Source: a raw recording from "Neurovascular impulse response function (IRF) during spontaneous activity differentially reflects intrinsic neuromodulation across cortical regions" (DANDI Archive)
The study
The authors use widefield imaging of dorsal cortex in awake, head-fixed mice to test whether the coupling between spontaneous neuronal activity and haemodynamics depends on neuromodulators, while tracking pupil, whisking and body movement.

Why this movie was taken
It is one of many resting-state recordings, not chosen for its content; no stimulus or drug is listed. A female Thy1-jRGECO1a mouse with GRAB-NE is seen through windows over both hemispheres, anterior up (the picture may be rotated or mirrored). Left: population neuronal calcium (jRGECO1a). Middle: norepinephrine (GRAB-NE). Right: total haemoglobin from reflectance (blood volume). All show the same field as change from each pixel's clip median; brighter is more. The 54 s excerpt comes late in a 6000-frame, 10 Hz recording. Calcium is sampled every 0.3 s, the others every 0.6 s with one interpolated frame between. Pupil stays above its recording median (29%); its largest mean (40%) is at 26-28 s, and whisking and movement means are highest at 24-28 s. Images are smoothed, single cells are not resolved, vessel artefacts can remain, and motion and bleaching were not corrected for this movie. Scale not recorded.

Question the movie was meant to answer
How do calcium, norepinephrine and blood volume vary over the cortex at rest, and how do they relate to each other and to arousal?

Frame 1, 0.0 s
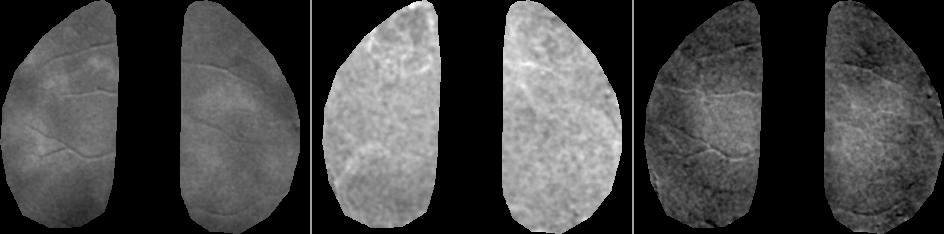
The system is the dorsal cortex of an awake mouse, where local neurons, brainstem neuromodulatory input and blood vessels interact. Thy1-jRGECO1a reports calcium, and so summed spiking and dendritic activity, mainly in excitatory pyramidal neurons. GRAB-NE reports extracellular norepinephrine, known from other work to come from widely branching locus coeruleus axons whose firing rises with arousal. Active neurons and astrocytes normally dilate arterioles, so blood volume follows activity by about a second or more, but norepinephrine can also constrict vessels (reviewed in PMC12516802). With no stimulus, the recording asks whether that coupling shifts as arousal drifts.

At the start, norepinephrine appears fairly high and broadly shared across both hemispheres, as expected for a diffuse projection. Calcium is more regional: modest patches of activity stand out in anterior-lateral and central cortex, with lower signal at the posterior edge of one hemisphere. Total haemoglobin is low in anterior and much of lateral and posterior cortex, but higher in a central-medial territory on both sides. Low volume under high norepinephrine could reflect constriction, or simply earlier neural activity; one frame cannot decide. The paired bright and dark vessel edges probably reflect slight brain movement, so they are not evidence of dilation.

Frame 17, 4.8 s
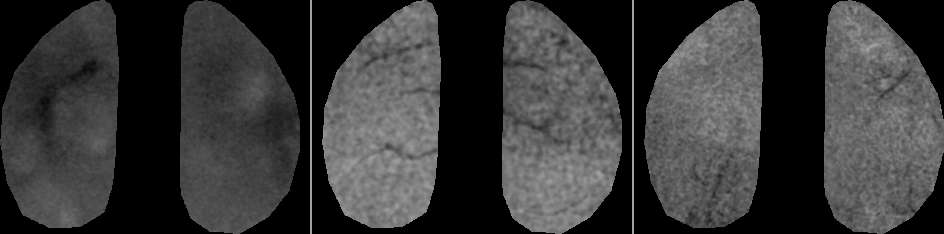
Cortical networks pass activity among regions within about a second, often in parallel across the hemispheres. Calcium is first strongest in matching central and anterolateral patches while lateral cortex is low. By 2.1–3.9 s it is higher in lateral and posterolateral areas, at 4.2 s one hemisphere's lateral cortex fires strongly almost alone, and at 4.8 s calcium is low overall, with an especially quiet arc in the other hemisphere. Such mirrored patterns probably reflect callosal and shared thalamic input to homotopic areas, which the one-sided burst shows is not obligatory.

Norepinephrine and blood volume instead swing broadly and mostly in opposition. The sensor peaks at 0.6 s, dips by 1.2–1.8 s, recovers at 2.4 s as haemoglobin falls, then is lowest at 4.8 s as volume rises, most clearly anteriorly. Falling norepinephrine could relax vessels, but these reversals take about half a second, fast for vascular tone. Vessels also appear dark in the norepinephrine map although it was corrected for haemoglobin absorption, so imperfect correction or motion may contribute. The constriction considered at the start therefore stays only a possibility.

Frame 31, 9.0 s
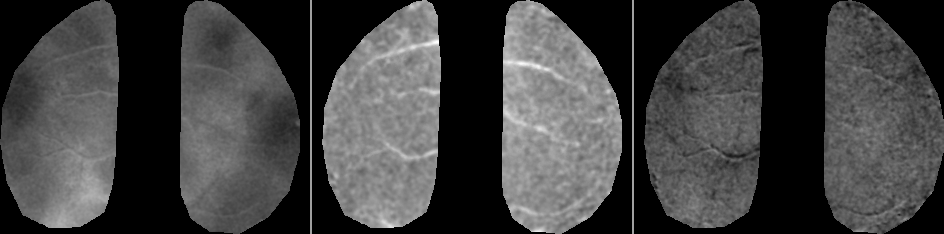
Cortical activity keeps switching between lateral and medial territories, with roughly matching areas of the two hemispheres taking part. Calcium rises in anterolateral patches at 5.4 s and posterolateral ones at 6.3–6.9 s. By 7.5 s the lateral cortex is quiet and central-medial cortex is relatively active; lateral patches return at 8.4–8.7 s, then give way to posterior-medial activity, strongest in one hemisphere. The quiet arc of 4.8 s reappears at 7.5 s, so it probably follows a boundary between functional areas, perhaps within sensorimotor cortex. Because such alternation occurs in under a second, it fits cortico-cortical and thalamic exchange better than slow neuromodulation.

The norepinephrine signal climbs to a small peak at 7.2 s, falls by 7.8–8.4 s and rebounds at 9.0 s, while haemoglobin mostly mirrors it. At 9.0 s the large vessels shine in the norepinephrine map and faintly in calcium, where release should not follow vessels. Vessels brighten and darken in the same way in a control mouse whose sensor cannot bind norepinephrine, so these lines reflect residual blood signal or movement. That control's field as a whole does not mirror haemoglobin, however, so the broad swings are not simply explained by absorption. Their speed still makes them weak evidence for norepinephrine-driven constriction.

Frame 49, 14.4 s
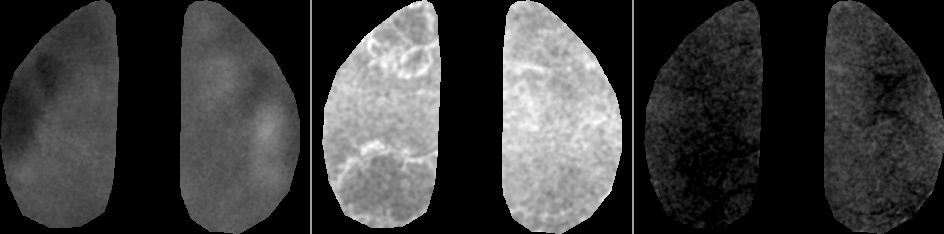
Blood volume now behaves partly as local neurovascular coupling predicts. Posterior calcium, strong in one hemisphere at 9.0 s, and central-medial firing on both sides from 9.3 s are followed by higher haemoglobin in that posterior cortex at 9.9–10.8 s and over part of the central block by 10.8 s. Active neurons probably drove this arteriolar dilation, although one sequence cannot prove it. Activity then moves to lateral patches near 12 s, and at 13.5–14.1 s both anterolateral margins fire strongly. At 14.4 s lateral cortex is quiet on one side and active on the other, so the hemispheres do not always act in parallel.

The norepinephrine signal peaks at 12.0 s and again at 14.4 s, dipping at 13.2 s between them, with haemoglobin opposite each time. Neither peak exceeds the brief high at 0.6 s. Branching vessels darken from 13.5 s, which suggests arterial constriction, and the pattern fits norepinephrine-driven tone, but haemoglobin drops about 1.8 µM in 1.2 s, which is fast. One posterior territory, sharply bounded by vessels, stays lower in the norepinephrine map despite little blood. Simple absorption would not predict this, and release is unlikely to stop at a vessel, so a weaker sensor response or imperfect blood correction is possible.

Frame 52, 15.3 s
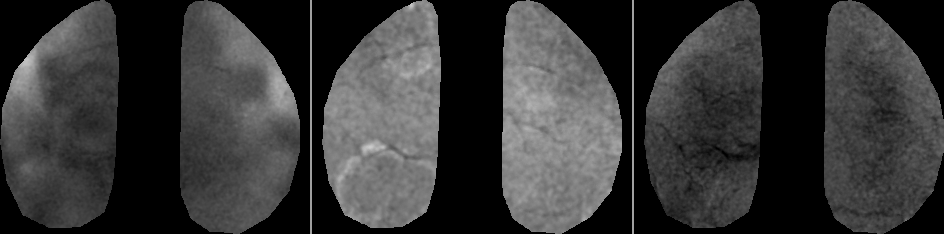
Cortical activity returns to a mirrored pattern. The one-sided lateral activity of 14.4 s fades by 14.7 s, then the anterolateral margins of both hemispheres become active by 15.0 s, first more strongly on the side that had been quiet. By 15.3 s both are strong beside a quieter, sharply bounded neighbouring area. Such a border suggests distinct functional areas, perhaps orofacial sensorimotor cortex, recruited together through callosal or thalamic input.

Blood volume recovers at the same time, most clearly in anterior and lateral cortex, while central-medial cortex stays low. This is too early to answer the 15.0 s activity, but it follows the bilateral anterolateral burst of 13.5–14.1 s by about 1.2 s and in the same territory, as neurovascular coupling predicts. The norepinephrine signal falls broadly, again opposite to haemoglobin, but the bounded posterior territory barely changes, so its contrast fades as surrounding cortex comes down to it. Long, vessel-shaped dark lines are visible, faintly even in calcium, so movement or residual blood signal explains those better than the arterial constriction suggested at 14.4 s.

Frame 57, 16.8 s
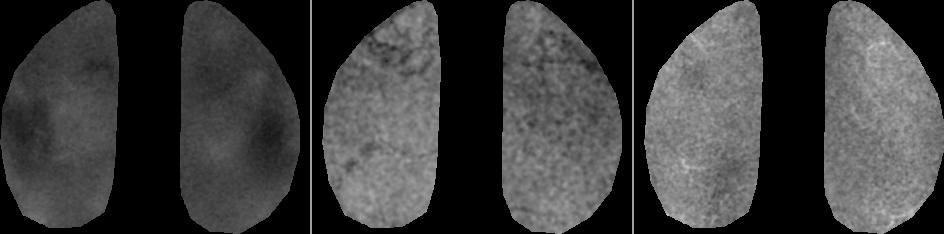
Blood fills the cortex progressively over this 1.5 s, in a slower, more orderly rise than the earlier swings. Haemoglobin climbs first in anterolateral cortex, then centrally and medially, until both hemispheres are high. The anterolateral lead fits dilation driven by the successive bursts there at 13.5–14.1 and 15.0 s, but central and posterior cortex also fill by 16.8 s without comparable earlier firing, so a shared vascular drive probably adds to it.

Calcium fades from the anterolateral margins, then central-medial patches fire on both sides at 16.2 s and are nearly gone by 16.8 s, leaving quiet lateral cortex. The central volume rise accompanies this burst too closely to be mainly its response.

The norepinephrine signal falls, mostly anteriorly, and the posterior territory's border disappears. A vessel on that border turns from bright to dark in this map as it brightens for haemoglobin, which suggests residual blood absorption there. Its gradual filling suggests arterial dilation, so some of the vessel changes attributed to movement or residual blood signal at 15.3 s may be real.

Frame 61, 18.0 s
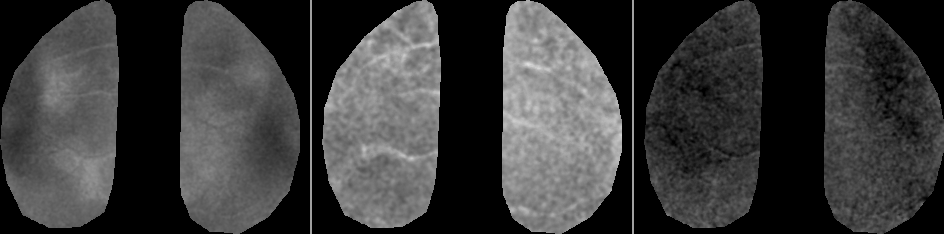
Cortical networks recruit anterolateral and then posterior-medial areas. The quiet lateral zones recover by 17.1 s as a small anterolateral patch appears in one hemisphere, followed by weak posterolateral activity there at 17.4 s. Both anterolateral cortices fire strongly at 17.7 s beside a quiet lateral area. This repeats the 15.3 s pattern, so the pair is probably a recurrently co-activated network. By 18.0 s it fades, while posterior-medial cortex is active.

Haemoglobin falls slightly until 17.4 s, then steeply by 18.0 s, most in lateral and anterolateral cortex, although normal coupling would soon raise volume after firing there. The norepinephrine signal rises broadly, which fits constriction, but most of the drop, about 1.9 µM, spans one 0.6 s sample, too fast for vascular tone alone and weakening the 16.8 s case for dilation. At 17.4 s an anterior vessel is bright for both norepinephrine and haemoglobin, favouring movement; at 18.0 s the posterior border vessel is opposite in the two, favouring residual absorption. The bounded posterior territory again looks lower.

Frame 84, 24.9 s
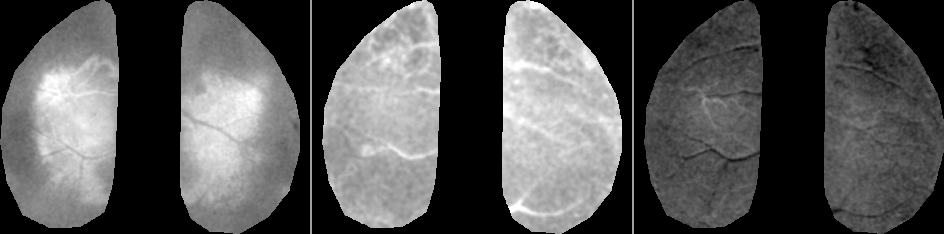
The cortex enters its most active state so far, probably as the animal begins to move, since whisking and movement are highest from 24 s. Before that, one hemisphere's lateral and anterior-medial cortex fires strongly at 19.8 s, largely alone, as the norepinephrine signal briefly rises. Weaker, roughly mirrored lateral patches follow at 20.4 and 21.9–22.5 s. Central-medial neurons then become active on both sides by 23.7 s and much more strongly by 24.9 s, with a sharp lateral border. Limb and trunk sensorimotor areas are probable members of this block, driven by motor commands and sensory feedback.

The norepinephrine signal climbs steeply by 24.9 s, including in anterior cortex where calcium rises much less. Haemoglobin was lower at 22.5 s, yet the sensor was dimmer, so absorption alone cannot explain this rise. Arousal-linked release is more plausible, although bright vessels still show contamination.

Blood volume has not yet risen broadly, as expected from vascular lag. A branching vessel brightens within one active area, perhaps an arteriole beginning to dilate, though movement could mimic this.

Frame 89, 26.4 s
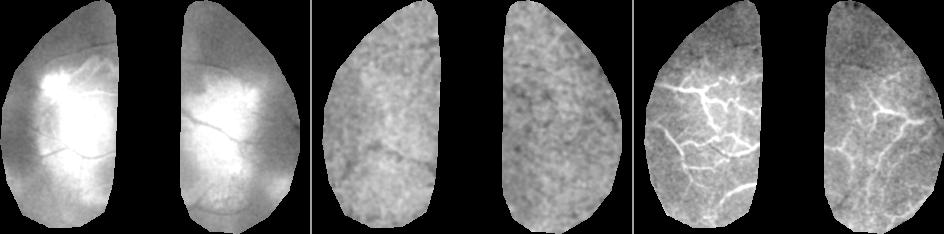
Functional hyperaemia now develops over the active cortex. Central-medial neurons keep firing in both hemispheres and their calcium is stronger by 26.1–26.4 s, consistent with continued movement. The small vessel tree seen at 24.9 s brightens steadily and its branches thicken, while other trees appear from about 25.5 s, including in the other hemisphere. Its gradual, branch-specific growth supports pial arteriolar dilation and makes the movement explanation allowed at 24.9 s less likely. Neighbouring dark vessels, probably veins, lag behind. Haemoglobin between the vessels also rises, but least in anterior cortex, where calcium stays low, so local neural activity probably shapes the response, about 1–2 s after strong firing began.

The norepinephrine signal holds its peak from 25.2 to 25.8 s, then falls by more than half in one 0.6 s sample while calcium remains high. Release may have been brief. Absorption by the incoming blood is a weak explanation, because central cortex dims more in the hemisphere that fills less, and anterior cortex dims too despite its small volume rise. An uneven correction or movement could still contribute.

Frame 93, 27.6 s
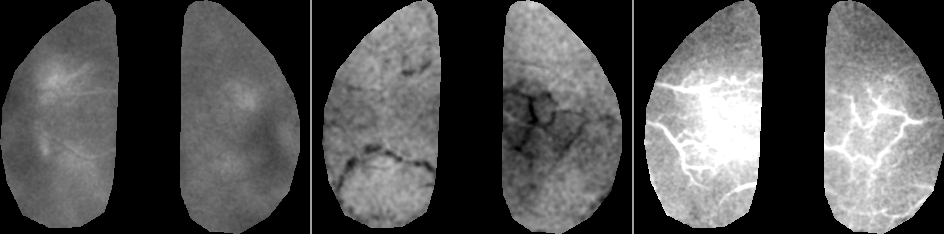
The cortical network ends its burst while functional hyperaemia keeps growing, the lag expected of neurovascular coupling. Central-medial calcium fades in step on both sides from 26.7 s, halves by 27.3 s, then drops to about a third of that within another 0.3 s, leaving small anterolateral patches. The two sides probably share the command or input that ends the burst. Pupil is at its largest in this period, so high arousal alone does not sustain the activity.

Haemoglobin instead climbs over the recently active block to a peak at 27.6 s, about 1.2 s after calcium peaked. Arterial branches filled first and the tissue between them follows, so blood has probably moved from dilated pial arterioles into the microvessels beneath. One hemisphere fills so far that the map reaches its upper limit and its branches can no longer be told from tissue; the other fills less between its branches, so the response is unequal.

The norepinephrine signal recovers somewhat anteriorly at 27.0 s, then drops everywhere by 27.6 s. Central cortex dims most in the less blood-filled hemisphere, where dark branches match haemoglobin-bright vessels. Absorption may explain those branches, but not this regional mismatch; uneven blood correction is likelier than local release.

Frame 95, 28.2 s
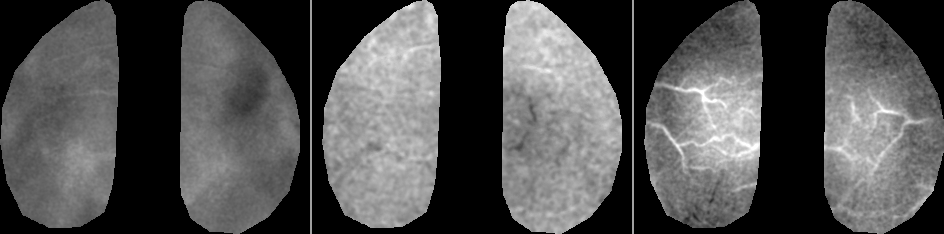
The vascular response to the movement burst begins to recede as neurons quiet down. The small anterolateral calcium patches fade on both sides, and by 28.2 s the site of one falls below its usual level, perhaps through local inhibition or loss of input. Weak posterior-medial activity persists or rises slightly.

Haemoglobin drops broadly. In the less filled hemisphere, where both can be followed, arterial branches and the tissue between them lose blood at a similar pace, roughly a third of their peak, so arterioles and downstream vessels empty together; the branches stay bright because they had filled more. The fuller hemisphere comes back within range and its branches reappear. Central cortex remains above its surroundings, so local dilation probably persists beneath a shared fall, with constriction and movement both possible causes of that fall.

The norepinephrine signal rebounds across the whole field within one 0.6 s sample. Anterior cortex is now highest, while central cortex in the hemisphere that had dimmed recovers most but stays about 2% below it, and its dark branches fade. This tracks blood loss better than new release, yet the branches remain haemoglobin-rich, so simple absorption is incomplete.

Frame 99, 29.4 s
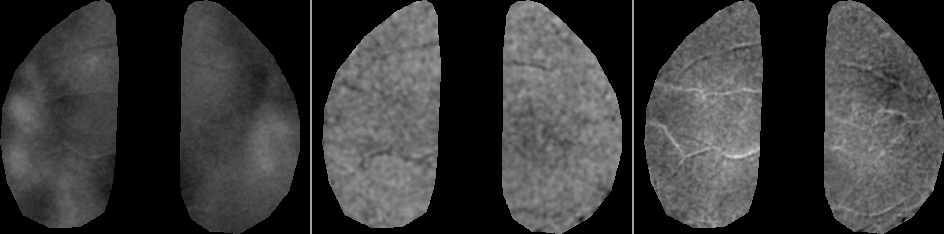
Functional hyperaemia is ending: the arterioles that supplied the movement burst return toward resting tone about two seconds after their neurons fell quiet. Their branches thin and fade stepwise in both hemispheres, and haemoglobin in central tissue falls nearly to that of its surroundings, while anterior cortex, which had gained little, stays near its usual level, so blood volume becomes almost uniform. This local, gradual retreat fits arteriolar recoil better than a shared fall. The sharp-edged vessel lines in all three maps at 29.4 s are probably movement.

Neurons resume alternating between areas. Lateral patches appear on both sides at 28.8 s, give way to weak posterior activity in one hemisphere at 29.1 s, and return more broadly at 29.4 s, while central-medial cortex stays quiet.

The norepinephrine signal falls steadily, most anteriorly, although blood there hardly changes, and central cortex in the previously blood-filled hemisphere dims while losing blood. Norepinephrine clearance as arousal wanes is therefore plausible, though imperfect blood correction remains possible.

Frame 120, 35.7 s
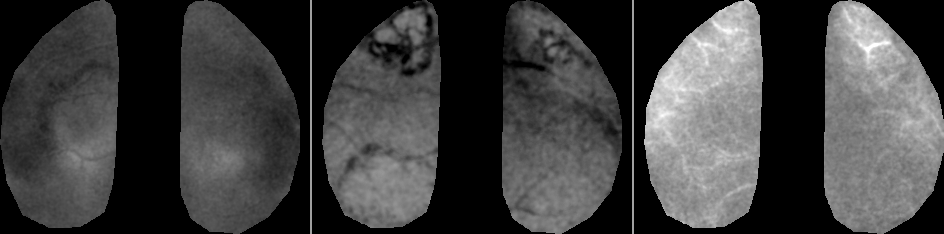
Anterior and lateral cortex now go through their own round of neurovascular coupling. After a general lull at 30.6 s, calcium rises in mirrored lateral and anterior-medial patches by 31.5 s and strongly in anterolateral cortex at 32.4 s. It weakens, then lateral and anterolateral cortex fires again at 33.9–34.8 s, hardest in one hemisphere, before giving way to central and posterior-medial activity by 35.4–35.7 s.

An anterior branching vessel is faintly haemoglobin-rich at 32.4 s and clear by 33.6 s, about one to two seconds after firing began. Its persistence suggests arteriolar dilation. Surrounding anterior and lateral tissue fills further at 34.8–35.4 s, again about a second after its neurons fired, while central cortex, spared by these bursts, lags. This reverses the 24.9–27.6 s pattern, strengthening the case that local neurons set where blood goes, although the broad rise at 35.7 s probably includes a shared drive.

The norepinephrine signal declines, most anteriorly, consistent with waning release after the movement, and a dark, vessel-like mesh grows there from 33.6 s. Diffuse release would not form a mesh. The same mesh was bright when the signal was high at 14.4 s, so these vessels seem to exaggerate whatever the field does, only partly matching haemoglobin branches. The bounded posterior territory, lower at 14.4 s, now exceeds the cortex ahead of it, as expected if its sensor responds less.

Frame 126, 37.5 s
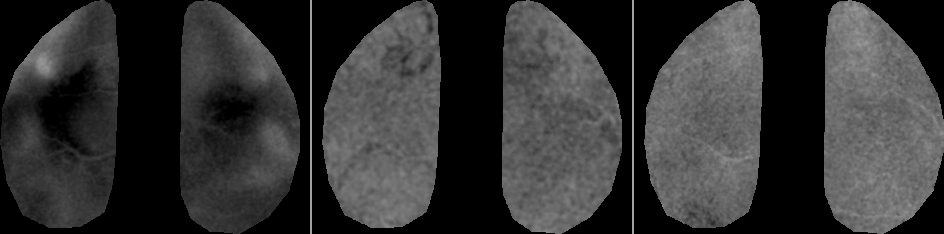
The arterioles that supplied the anterior and lateral bursts now recoil, ending this round of hyperaemia. Haemoglobin stays high to about 36.0 s, then falls progressively. Lateral tissue empties, and the branching anterior vessel thins and fades until it is barely visible by 37.2 s. This retreat over more than a second fits returning arteriolar tone, but posterior cortex also loses blood, so a shared fall is probably superimposed.

Neurons switch back to lateral networks. Central and posterior-medial calcium fades by 36.0 s. Anterolateral patches fire on both sides at 36.6 s, a posterolateral one follows at 37.2 s mainly in one hemisphere, and several are active by 37.5 s, while central cortex falls deeply quiet on both sides, perhaps through inhibition or lost input. Blood volume has not yet answered this firing.

The norepinephrine signal recovers part way from its 36.0 s low, most anteriorly, and the anterior mesh fades as it does, leaving the map nearly uniform. Falling blood absorption could add to this, but it cannot be the whole cause, because the bounded posterior territory dims slightly while losing blood. A weak sensor response with imperfect blood correction there is likelier than a local drop in norepinephrine.

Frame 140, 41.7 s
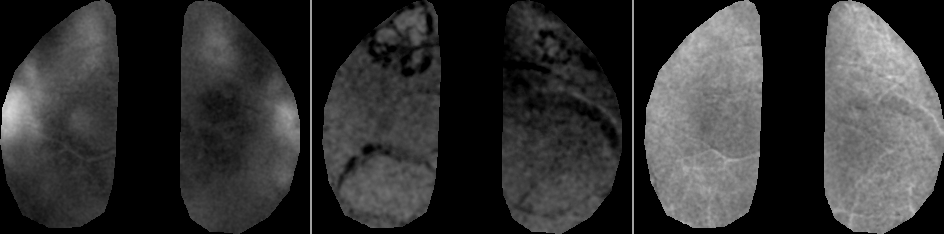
Blood fills almost the whole dorsal cortex over about three seconds, following a series of brief local bursts. Haemoglobin dips slightly at 37.8–38.4 s, then rises in anterior, lateral and posterior cortex while central cortex, quiet throughout, lags. The timing fits local coupling: posterolateral neurons fire in one hemisphere at 37.8 s and posterior cortex on that side fills by 39.0–39.6 s, ahead of the other side, which fires posterolaterally at 39.9 s and fills by 40.8–41.4 s. The anterolateral firing of 36.6–37.5 s, repeated on both sides at 38.7 s, could likewise have driven the anterior filling. Some shared dilation may add to it, because calcium averaged over the field stays low.

The norepinephrine signal falls over the same period, by about 1.7%, to its lowest level. Waning release could be relaxing vessels, while the sharpening dark mesh shows vessel contamination. The bounded posterior territory again falls less than its surroundings although blood-rich, and a lateral vessel is bright in both maps beside a band dark in both, so absorption alone fails. Paired vessel edges at 39.6 s probably reflect movement.

Both lateral cortices fire strongly by 41.7 s, too late to have caused the filling.

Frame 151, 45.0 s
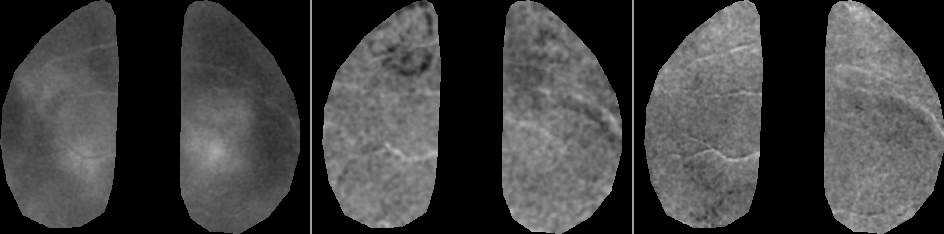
Blood volume crests over anterior and lateral cortex, then drains. Lateral cortex quiets on one side by 42.3 s while anterolateral firing continues on the other; mirrored anterolateral areas fire strongly at 43.2 s, and central-medial cortex follows briefly on both sides at 43.5 s. Anterior and lateral haemoglobin is highest near 43.8 s, with an anterior branching vessel bright at 42.9–43.8 s. Arteriolar dilation driven by the 41.7 s lateral burst probably contributed, since the peak lags it by about two seconds, but the preceding fill makes its share uncertain. Blood then falls broadly by 45.0 s, notably posteriorly in one hemisphere, too widely for local recoil alone.

Calcium, quiet laterally from 43.8 s, shifts to posterior-medial cortex on both sides, asymmetrically, by 45.0 s.

The norepinephrine signal creeps up from its low at 42.0 s, while haemoglobin is still rising, then climbs steeply between 44.4 and 45.0 s. Whisking has roughly doubled since 40–42 s, so arousal-linked release is plausible, and the order is compatible with constriction following it. Loss of the dark anterior mesh shows that vessel contamination also changes. The posterior border vessel turns bright for both norepinephrine and haemoglobin, with vessel edges also visible in calcium, so movement probably contaminates it.

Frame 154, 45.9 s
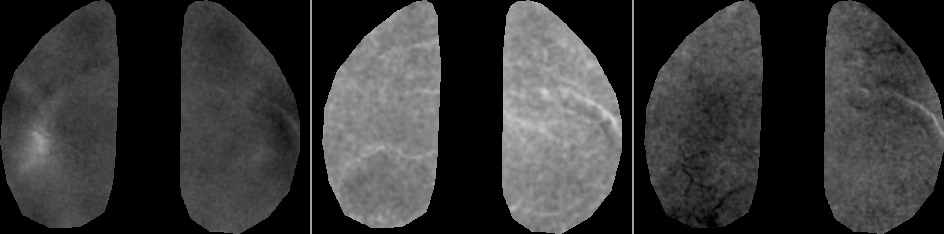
Pial arterioles probably constrict now, emptying blood from cortex that has just been active. Haemoglobin falls throughout this 0.9 s, deepest in posterior and central cortex of one hemisphere, where a dark branching tree emerges; darker branches also appear anteriorly in the other. The posterior-medial firing of 45.0 s should soon raise volume, so a shared constrictor drive may be outweighing local dilation, though its response may still be pending.

The norepinephrine signal climbs broadly as the dark anterior mesh dissolves, consistent with arousal-linked release plus reduced blood absorption. The bounded posterior territory again stays lower despite little blood, recreating the 14.4 s state. This recurrence, with branches darkening progressively, makes the constriction I discounted at 15.3 s more plausible. A lateral vessel bright in both maps remains probable movement.

Neuronal activity leaves posterior-medial cortex by 45.3 s, recruits both lateral cortices unequally by 45.6 s, then concentrates in one posterolateral patch, too locally for diffuse norepinephrine to explain.

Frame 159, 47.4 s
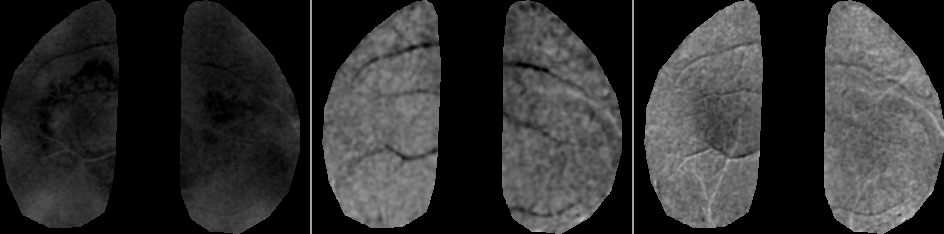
Posterior arterioles now switch from probable constriction to dilation, and blood returns to the cortex. Haemoglobin stays low until 46.5 s. A branching posterior vessel then appears faintly at 46.8 s and brightens stepwise to 47.4 s, in the region where a dark tree stood earlier. This comes about two seconds after the posterior-medial firing of 45.0 s, so the response I called pending at 45.9 s has probably arrived. Most other cortex fills too, suggesting shared relaxation, but central cortex in that hemisphere lags.

Neurons meanwhile enter a lull. Posterolateral calcium fades, a brief lateral patch appears at 46.5 s, and by 47.4 s the quiet arc is deep on both sides. Excess blood is unlikely to explain it where central haemoglobin is low.

The norepinephrine signal falls broadly from 46.5 s and the posterior territory's border fades. Waning release could permit dilation, but returning blood absorption also fits. The border vessel, dark for both norepinephrine and haemoglobin but bright in calcium, points to movement.

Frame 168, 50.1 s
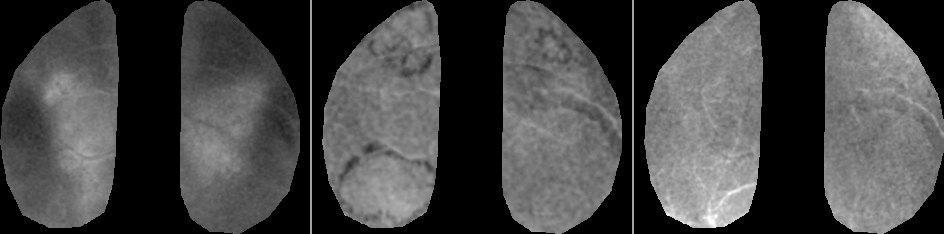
Cortical networks leave their lull in one forward-moving sequence. Small lateral and central calcium patches flicker at 48.0–48.3 s, mainly in one hemisphere; posterior neurons there become active by 48.9–49.2 s, and central-medial cortex fires strongly on both sides by 50.1 s beside quiet lateral cortex. This resembles the 24.9 s state, but more weakly and with body movement averaging only about half its level then.

The posterior vessel tree seen at 47.4 s largely fades by 48.3 s, too fast for a sustained dilation, so movement probably exaggerated the response described then. A thicker tree then appears by 49.8 s and brightens, within about a second of local firing, consistent with early arteriolar dilation. Central tissue also fills, too early to answer its own burst.

The norepinephrine signal sinks to a low at 48.6–49.2 s, then rises together with haemoglobin. Absorption alone would not do this, making renewed release plausible. Yet the blood-rich posterior territory becomes brightest, sharply vessel-bounded, so imperfect blood correction remains likely there.

